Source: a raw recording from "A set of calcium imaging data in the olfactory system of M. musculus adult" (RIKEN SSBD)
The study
In vivo two-photon calcium imaging of the adult mouse olfactory system, from sensory neurons to mitral/tufted cells, comparing activity during nasal airflow and during odors at several dilutions.

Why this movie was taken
It is one trial of a series with amyl acetate and ethyl hexanoate at several dilutions plus blanks. This trial is amyl acetate 1:300 (inferred from the file label) in a living, tracheotomized mouse under artificial sniffing, one cycle per 0.6 s (inferred). GCaMP3 (brighter when calcium rises) is imaged in mitral/tufted cells of the olfactory bulb, inferred to be dendrites in glomeruli. Both panels show the same 509 x 24 µm strip. Top: fluorescence, gray. Bottom: dF/F against the mean of 48-53 s; black no change, red +30%, yellow +80%, white +150% or more, blue -25%, cyan -50%. The 207 frames are 0.106 s apart, each the mean of 3 scans, from 48.0 to 69.8 s of a 73 s recording. Odor times are not recorded; onset near 55 s is inferred from sampled trials of the series, offset is unknown. No motion or bleaching correction, so tissue shifts can mimic signal changes; detector offset is not subtracted. The recording was not chosen for its content and may be uneventful.

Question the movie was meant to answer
Does calcium signal in the strip change around the odor period or with the sniff cycle, and if so where, when and in which direction?

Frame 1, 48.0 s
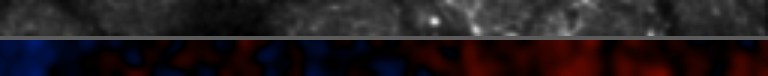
Mitral and tufted cells, the output neurons of the olfactory bulb, are resting here before the likely odor, with modest calcium differences between regions. Each cell typically sends its apical dendrite into one glomerulus, where a tuft receives glutamate from sensory axons sharing a receptor type, while periglomerular and short-axon cells shape that input through inhibition. GCaMP3 in these dendrites reports calcium entering through synaptic receptors and voltage-gated channels, lagging the spikes by tenths of a second.

The strip probably crosses several glomeruli: patches of mottled, labelled neuropil are separated by darker gaps, perhaps borders or vessels, and the small bright spots may be dendrite cross-sections or cell bodies. The brightest neuropil sits slightly above its own 48–53 s mean, whereas the tissue at the far opposite end sits slightly below it. Airflow alone can drive sensory neurons, as other work shows, so glomeruli at different points in the 0.6 s sniff cycle could produce this pattern; slow drift, tissue movement or noise could too, and one frame cannot separate them.

Amyl acetate should test which glomeruli are excited, which are suppressed, and whether odor reshapes any sniff-locked rhythm.

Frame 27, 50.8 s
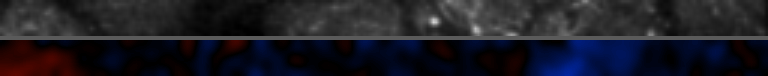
Mitral and tufted cells are already paced by airflow: calcium in the glomerulus-like regions rises and falls once per 0.6 s sniff, with no sustained change before the likely odor. The bright neuropil, the middle patch, the region beyond the border and the glomerulus between border and bright neuropil swing together by about 2-6% either way. The in-between glomerulus swings most, from 8% above baseline at 48.6 s to 8% below at 49.5 s. The far end patch does the reverse by 3-4%, while its neighbor follows the majority.

In other work, sensory and output neurons lock to sniffing without odor, partly because sensory neurons respond to mechanical force (PMC7378796). The far patch may receive its volley half a cycle later, or be inhibited while the others are excited. A blank trial shows the same rhythm and pairing, so odor is not needed. Sideways tissue movement at the sniff rate stays below about 0.05 µm, too little to explain it readily, though a small focus shift is not excluded. An odor response would need to outlast or exceed these swings.

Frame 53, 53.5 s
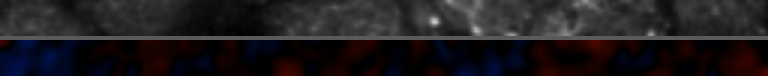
Mitral and tufted cells are still at rest, and the airflow rhythm continues unchanged, with no sustained rise or fall before the likely odor. The in-between glomerulus peaks at about 51.0, 51.6, 52.2 and 52.8 s and is low half a cycle later, roughly 5-9% above and 4-7% below baseline. The bright neuropil and middle patch move with it, more weakly, and the far end patch continues to oppose it.

The even 0.6 s spacing fits one sensory volley per sniff, and no slower rhythm near 1.8 s accompanies it. The dip at 53.1-53.2 s crosses several glomerulus borders because these regions share a sniff phase, and it is only slightly deeper than earlier troughs, so it needs no separate wave of inhibition or focus shift. The opposed far patch argues against a uniform change in brightness. It suggests glomeruli differ in when airflow excites or inhibits them, although tissue movement could still alter swings this small.

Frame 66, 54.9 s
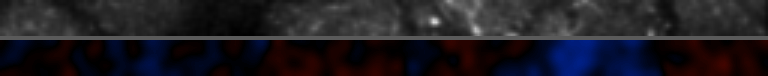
Mitral and tufted cells still follow the sniff around rest, with no odor response yet just before the inferred onset. The in-between glomerulus is low at 53.7, 54.3 and 54.9 s, about 6-8% below baseline, and high at 54.0 and 54.6 s. The bright neuropil shares the first two troughs but is already back near baseline at 54.9 s, so the last dip lies mainly in the in-between glomerulus. The far end patch again opposes the rhythm, slightly up at 53.7 and 54.3 s and down at 54.0 and 54.6 s.

The 53.7 s drop is no larger or faster than the other sniff troughs, so a separate focus shift is not needed to explain it. Airflow-timed glutamate release, followed by calcium clearance or brief inhibition, would produce such swings.

Beyond the border, calcium averages about 4% above baseline from 53.9 s, a weak elevation that a blank trial lacks at this time. It is too small to call a response.

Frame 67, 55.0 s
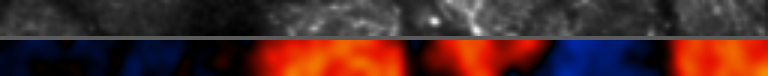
Mitral and tufted cells now show their first clear odor-like response: calcium jumps to roughly 30-45% above baseline within about 0.1 s in three separate patches, probably glomeruli. These are the large patch near the middle of the strip, the bright neuropil around its brightest processes, and the region beyond the border that had been faintly raised. This far exceeds the earlier sniff swings.

The timing fits the inferred onset, so amyl acetate probably reached matching receptors on one inhalation, and sensory axons released glutamate in a synchronized volley onto these tufts. Tufted cells that amplify such input in other work (PMC12044044) could help make the rise so steep. Movement fits poorly, because the rises stop at tissue borders, and a blank trial has no jump here.

Between two excited patches, one glomerulus stays about 8% below baseline. It was due for a sniff trough of this depth, so odor-driven suppression is not needed to explain it. The opposite end stays near or slightly below baseline.

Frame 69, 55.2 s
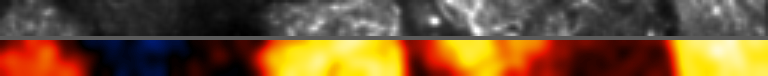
Mitral and tufted cells in the three responding glomeruli keep loading calcium, and a fourth glomerulus joins late. The early three reach roughly 80% above baseline or more by 55.1 s, at least in their strongest parts, then climb more slowly, highest in the region beyond the border. That slowing suggests the sensory volley is passing its peak or that inhibition is building, although GCaMP3's own kinetics could contribute.

The far end patch is barely above baseline at 55.1 s, then jumps to about 40% by 55.2 s, some 0.2 s behind the others but within one sniff cycle. Its receptors may bind amyl acetate more weakly, so its axons reach threshold later; early inhibition could also delay it. This lag fits its earlier tendency to oppose the bright neuropil.

The glomerulus between excited patches rises from below to slightly above baseline, which argues against sustained suppression there. Weak input or stray light from its neighbors could explain this. The region beside the far end patch stays slightly below baseline, so recruitment remains selective.

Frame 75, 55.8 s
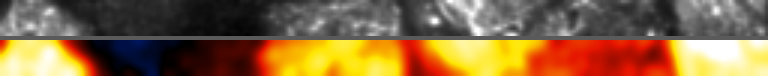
Mitral and tufted cells respond to what looks like a second odor-laden sniff. The bright neuropil and the region beyond the border sag slightly until about 55.4 s, then climb again; the latter averages about 135% by 55.6 s, with parts near 150%, one 0.6 s cycle after the first jump. Each inhalation probably drives another sensory volley before GCaMP3 has dimmed, so the signals stack.

The far end patch steps up twice, to about 70% by 55.4 s and above 100% by 55.7 s, its second rise again slightly late. The middle patch instead peaks near 55.4 s and declines without a clear second step, perhaps through feedback inhibition or failing sensory input.

The glomerulus between excited patches sinks back toward baseline, then reaches about 30% at 55.7 s and holds. Its delay after an already bright neighbor weakens the stray-light explanation and favors weak input summing across sniffs. The region beside the far end patch stays 2-4% below baseline for longer than a full sniff, missing its usual upswing. A blank trial lacks this, so odor-evoked lateral inhibition or loss of airflow-driven input is likely there.

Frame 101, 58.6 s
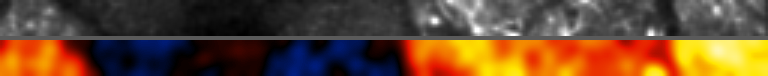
Mitral and tufted cells now split into brief and lasting responders, and the lasting ones pulse with every sniff. The middle glomerulus falls from about 80% at 55.8 s to 5% by 56.8 s, then sits 5% below baseline and loses the sniff rhythm it had at rest. Its sensory drive has therefore probably failed. Strong odor can make glutamate input adapt quickly (PMC8059884), and in this glomerulus ethyl hexanoate at 1:900 gives a response lasting about 6 s while 1:100 gives a similarly brief one. Local inhibition could add to this.

The far end patch swings between peaks of 120% falling to 90% and troughs of 75% falling to 50%. The region beyond the border and the bright neuropil pulse together, nearly opposite to it, as all three slowly fade. Each inhalation evidently renews their input at its own phase.

The in-between glomerulus instead builds to about 55% by 57.7 s and largely holds, supporting slow summation. The far patch's neighbor stays about 4% below baseline. From about 57.8 s, a narrow zone beside the silenced middle glomerulus starts to climb, from 30% to 45-50%.

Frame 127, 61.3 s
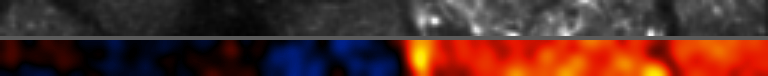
Mitral and tufted cells in the lasting responders keep receiving a volley each sniff while their drive runs down, until the last glomerulus to join drops out first. The far end patch still peaks at 58.9, 59.4, 60.1 and 60.7 s, from about 80% down to 57%, with troughs near 35%. Its next peak, due at 61.3 s, is missing and calcium is almost at baseline. Odor probably ended near 61 s: in companion trials with weaker odor, responses in two other glomeruli also begin their final fall at about this time.

The region beyond the border pulses nearly opposite to the far patch, reaches 63% at 61.0 s and drops to about 36% by 61.3 s. The bright neuropil declines more gently, from peaks of 70% to about 52%, and the in-between glomerulus stays near 40-45%.

The narrow zone beside the middle glomerulus rises steadily to nearly 80% with little sniff rhythm and becomes a distinct structure about 7-8 µm wide, probably a cell body or thick dendrite loading calcium late. A blank trial lacks it, so slow tissue drift is unlikely. The middle glomerulus stays 5-7% below baseline without its sniff rhythm.

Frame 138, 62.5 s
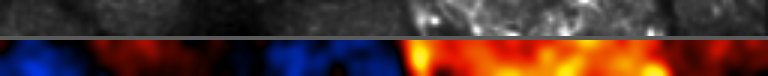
Mitral and tufted cells in the in-between glomerulus gain calcium just as the odor-excited patches on either end shut down. Averaged over a sniff, it rises from about 40% at 61.3 s to 55% by 62 s, with peaks of 63-64% at 62.1 and 62.7 s. Release from inhibition when the odor leaves is a likely cause; lingering excitation among tufted and mitral cells, which outlasts sensory input in other work (PMC12044044), could help.

The bright neuropil holds a sniff average near 40% while swinging between about 30 and 57%. It peaks as the in-between glomerulus dips, whereas the two rose together before odor. Such a reversal is hard to get from simple movement and suggests that the odor changed the timing of input or inhibition.

The region beyond the border fades to about 12% by 62.5 s. The far end patch passes below baseline to about -10% and loses its sniff rhythm, much like the middle glomerulus. Lost airflow-driven input or lasting inhibition could explain both. The far patch's neighbor ends about 10% above baseline, probably released from inhibition. The narrow edge structure stays high.

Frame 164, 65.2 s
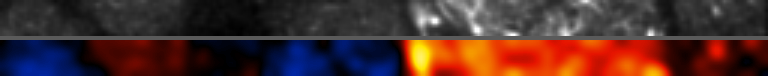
Mitral and tufted cells in two adjacent glomeruli hold a prolonged calcium elevation and take turns within each sniff. The bright neuropil peaks at about 62.9, 63.5, 64.1 and 64.7 s, near 50-58%. The in-between glomerulus peaks about 0.3 s away, at 62.7, 63.2, 63.9, 64.4 and 65.0 s, its peaks easing from 63% to 53% and its troughs from 45% to 33%. Before odor these glomeruli rose together, and in a blank trial they stay together throughout, so odor has probably shifted when one of them is excited or inhibited. Sideways movement is too small to explain this.

Beyond the border, most neuropil is within about 15-18% of baseline and easing, but one small spot, probably a dendrite or cell body, pulses with the sniff between about 15 and 40%, so airflow-timed input still reaches it.

The middle glomerulus and far end patch stay 8-11% below baseline and almost without rhythm; the blank lacks such undershoots, so slow drift is unlikely. The far patch's neighbor keeps swinging, often above baseline. The narrow edge structure stays near 90-100%, almost unmodulated.

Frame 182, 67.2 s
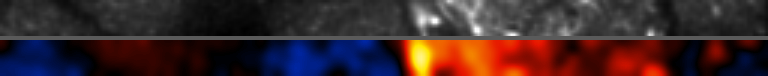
Mitral and tufted cells in the in-between glomerulus are losing their prolonged calcium elevation, and the sniff alternation rides on that decline. Its peaks fall from about 50% at 65.7 s to 45% at 66.3 s and 34% at 66.8 s, and its troughs from about 30% to 14% by 67.2 s. The bright neuropil peaks in between and ebbs more slowly, from about 45% to 37%.

Reversals about every 0.3 s match half a sniff, so airflow-timed input probably reaches the two glomeruli at different phases. The far end patch begins to recover from its undershoot: its sniff rhythm returns at about 2%, easing toward baseline at 65.7, 66.3 and 66.8 s with the in-between glomerulus, which it opposed before odor. Its neighbor peaks opposite, as before. The far patch therefore keeps its old timing, and the in-between glomerulus is the one that has reversed.

The narrow edge structure holds near 100%, and the middle glomerulus stays about 9% below baseline with no detectable rhythm. Movement strong enough to drive the rhythm elsewhere should have reached the middle glomerulus too.

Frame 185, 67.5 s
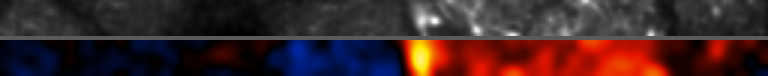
Mitral and tufted cells in the in-between glomerulus reload calcium for another cycle, from an average of about 14% to 26% by 67.5 s, roughly one 0.6 s sniff after their 66.8 s peak but lower than it. The bright neuropil falls from about 36% to 18%.

The fall is already under way at 67.3 s, before the in-between glomerulus brightens at 67.4 s, and structures stay in place. That stagger favors sensory volleys or inhibition arriving at different sniff phases over a single focus shift, though a small one could still contribute.

The far end patch again eases toward baseline with the in-between glomerulus, from about -7% to -3%, and its neighbor sinks from 6% above baseline to slightly below. This repeats the earlier phase relation. The narrow edge structure, near 100%, and the suppressed middle glomerulus barely change.

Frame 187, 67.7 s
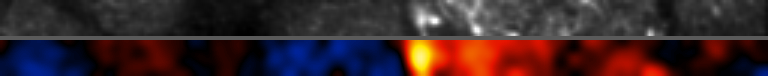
Mitral and tufted cells swing into the opposite half of the sniff alternation. The bright neuropil reloads calcium from about 18% to 30%, reaching 40% around its brightest processes, while the in-between glomerulus drops from 26% to 12% and approaches baseline in places. It is already as low as in its 67.2-67.3 s trough and was lower still one trough earlier in drive, so its prolonged elevation is probably still ebbing beneath the rhythm.

The far end patch again follows the in-between glomerulus, sinking to about 8% below baseline, while its neighbor rises to about 7% above. Because distant regions repeat these pairings, a shared airflow clock probably times their input. Sniff-linked tissue movement could share that clock, but the middle glomerulus shows no rhythm at all. The in-between fall is no faster than falls this tissue showed during the odor, so GCaMP3 clearance can account for it. The narrow edge structure and suppressed middle glomerulus still barely change.

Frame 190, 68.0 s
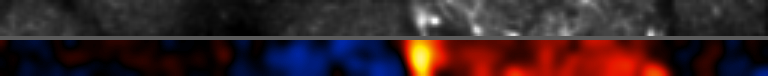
Mitral and tufted cells in the in-between glomerulus begin another calcium load, flipping the sniff alternation again. Their trough is deepest at 67.8 s, about 7% above baseline and close to one 0.6 s sniff after the previous low. They rise slightly at 67.9 s, then reach about 20% on average by 68.0 s.

The bright neuropil instead declines steadily, from about 30% to 15%, starting before the in-between glomerulus rises. A gradual fall beside a quicker rise fits GCaMP3 clearing after one sensory volley while another, later-phased volley arrives next door. A single focus shift should change both together, although breathing-linked movement could still add to the jump.

The far end patch eases to near baseline by 68.0 s as its neighbor loses most of its small rise, repeating their earlier pairing. The narrow edge structure stays near 100% and the middle glomerulus remains suppressed and without rhythm.

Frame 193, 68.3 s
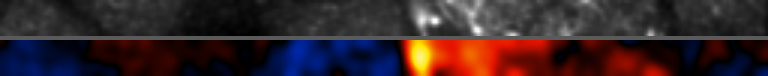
Mitral and tufted cells complete another sniff alternation. In the in-between glomerulus, calcium peaks at about 23% at 68.1 s, below its 67.5 s peak, eases at 68.2 s and drops to about 8% by 68.3 s. That approaches its last trough, so the remaining elevation here is probably carried largely by volleys renewed each cycle, and these are weakening.

The bright neuropil begins reloading by 68.2 s, before its neighbor's steepest loss, and reaches about 30% on average, 40% around its brightest processes. This stagger again favors differently timed input. The loss of about 15% within 0.2 s is no faster than falls seen here during the odor, so GCaMP3 clearance could produce it, although slight sniff-linked focus movement may add to it.

The far end patch sinks from 68.1 s, leading the in-between glomerulus slightly, as its own neighbor rises to about 5% above baseline. These two distant regions therefore keep their opposed pairing. The narrow edge structure and the suppressed middle glomerulus hold steady.

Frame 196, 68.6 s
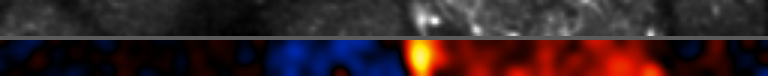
Mitral and tufted cells in the in-between glomerulus load calcium for another sniff cycle. Their low point, about 5% above baseline, comes at 68.4 s, one 0.6 s sniff after the 67.8 s trough. A partial rise follows at 68.5 s, then they reach about 19% on average by 68.6 s. This peak is lower than those at 67.5 s (about 26%) and 68.1 s (about 23%), so sniff-driven input still works but the elevation keeps declining cycle by cycle.

The bright neuropil falls gradually from about 30% to 12%, starting before the in-between glomerulus rises steeply. This again fits GCaMP3 clearing here while a later-phased volley arrives there, though breathing-linked movement may add to the contrast.

The far end patch eases close to baseline as its neighbor loses its small rise, keeping their usual pairing. The narrow edge structure and suppressed middle glomerulus hold steady.

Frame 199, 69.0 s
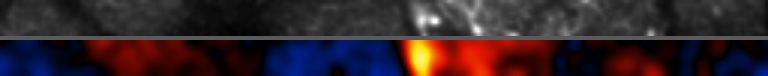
Mitral and tufted cells in the in-between glomerulus clear their latest calcium load, falling from about 19% at 68.6 s to 4% by 69.0 s, and the part nearest the bright neuropil dips to about baseline. Peaks and troughs have both been shrinking, so little tonic elevation seems to remain, and each cycle's signal probably depends on a fresh airflow-timed volley.

The bright neuropil starts reloading at 68.7 s, before the steepest loss next door, and reaches about 20%, near 30% around its brightest processes. That is less than its previous peak of about 30%, so it is ebbing too. The in-between fall is spread over about 0.3 s with structures in place, which suits GCaMP3 clearance, though sniff-linked movement could still contribute.

The far end patch sinks from 68.7 s, and its neighbor rises to about 11%. The narrow edge structure and suppressed middle glomerulus hold steady.

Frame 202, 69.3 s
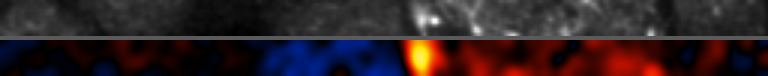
Mitral and tufted cells in the in-between glomerulus reload calcium once more, about one 0.6 s sniff after their 68.6 s peak. They are still low at 69.1 s, with the part nearest the bright neuropil slightly below baseline, then climb over two steps to about 12% on average by 69.3 s. This is again weaker than the previous peak. The rise is uneven: strongest toward the border, up to about 35% in a bright spot there, and only to 5-10% on the side facing the bright neuropil, so sensory input or local inhibition probably varies within this glomerulus.

The bright neuropil is already fading at 69.1 s, before that rise, and falls from about 20% to 10%. Gradual change in both directions suits GCaMP3 clearance and a later-phased volley better than an abrupt focus shift, although sniff-linked movement could still contribute.

The far end patch eases from below baseline to near it as its neighbor loses most of its rise, keeping their usual pairing. The narrow edge structure stays high and the middle glomerulus suppressed.

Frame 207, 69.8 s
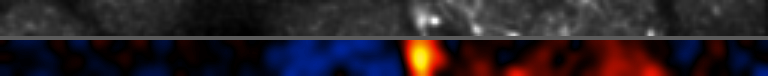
Mitral and tufted cells complete one more sniff alternation, the last one recorded. The bright neuropil loads calcium from about 10% to 20% by 69.5 s, near 30% around its brightest processes, then clears to about 5% by 69.8 s. The in-between glomerulus is already falling at 69.4 s, is lowest around 69.6 s, slightly below baseline, and reloads to about 9% by 69.8 s. Little tonic elevation remains in either, so each rise probably needs a fresh airflow-timed volley, and the odor's aftereffect is nearly spent there. The far end patch sinks until 69.6 s and returns to near baseline as its neighbor rises and fades.

The narrow edge structure finally starts to fade, its core easing from about 100% at 69.0 s to 84% by 69.8 s. The middle glomerulus stays about 10% below baseline without a sniff rhythm, some 13 s after its response ended. A blank trial shows neither state, so both are probably odor aftereffects: lasting loss of sensory input or inhibition in the glomerulus, and slow calcium clearance or prolonged firing in the edge structure.

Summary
Mitral and tufted cells receive glutamate from sensory axons in glomeruli, and local inhibition shapes that input. From 48 to 54.9 s, calcium follows each 0.6 s sniff by about 2-6% either way, with the far end patch opposite to the other regions. At 55.0 s it jumps in three: the middle glomerulus, the bright neuropil and the region beyond the border. The far end patch follows at 55.2 s, and the lasting responders then pulse with each sniff. The middle glomerulus is back to 5% by 56.8 s, stays 5-10% below baseline and loses its sniff rhythm. The in-between glomerulus sums slowly to about 55% by 57.7 s, while the far patch's neighbor is held about 4% below baseline. Odor drive probably ends near 61 s: the far patch stops and undershoots, the region beyond the border fades, and the in-between glomerulus rises again to peaks of 63-64%. Afterwards it alternates with the bright neuropil within each sniff as both ebb toward baseline by 69.8 s. A narrow structure beside the middle glomerulus climbs from about 57.8 s to near 100% and only begins to fade at the end.

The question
Yes. Calcium rises in selected glomeruli at 55.0-55.2 s, far beyond the resting swings, and falls below baseline in others. A blank trial has no such jump; its changes stay around 10-20% or less even at sniff peaks, so odor is the likely cause. Sniff modulation is clear throughout: it is present before odor and in the blank, grows to about 10-18% in the excited glomeruli, and disappears in the middle glomerulus. Odor also shifts its timing, reversing the in-between glomerulus by half a cycle. Sideways movement at the sniff rate is under about 0.05 µm, and a shared focus shift would not silence one glomerulus and reverse another, so most of this rhythm is probably neural. Stimulus and airflow times are not recorded, and one trial per condition was compared.

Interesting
1. The middle glomerulus responds for under 2 s, then stays low for about 13 s without sniff rhythm. It does much the same with ethyl hexanoate at 1:100, but at 1:900 it responds, sniff-locked, for about 6 s. Stronger odor may shut down its sensory input, as rapid glutamate adaptation at higher concentration suggests in other work (PMC8059884). I am confident of the sequence, moderately of the cause. Imaging glutamate or sensory axons there would separate this from inhibition.

2. The in-between glomerulus rises with the bright neuropil before odor but opposite to it afterwards, while the far patch keeps its timing. Odor may unmask a different volley, or inhibition at its former peak. I am confident of the reversal, not the mechanism. Recording airflow and blocking GABA receptors locally would help.

3. The narrow edge structure, about 7-8 µm wide, appears in all four odor trials compared and not in the blank. It starts about a second after the middle glomerulus stops, early or late, and in the other three odor trials it fades largely or fully by the end. It is probably a cell or thick dendrite, released from inhibition or firing persistently, and not tissue drifting into focus. Volumetric imaging with electrical recording could identify it.

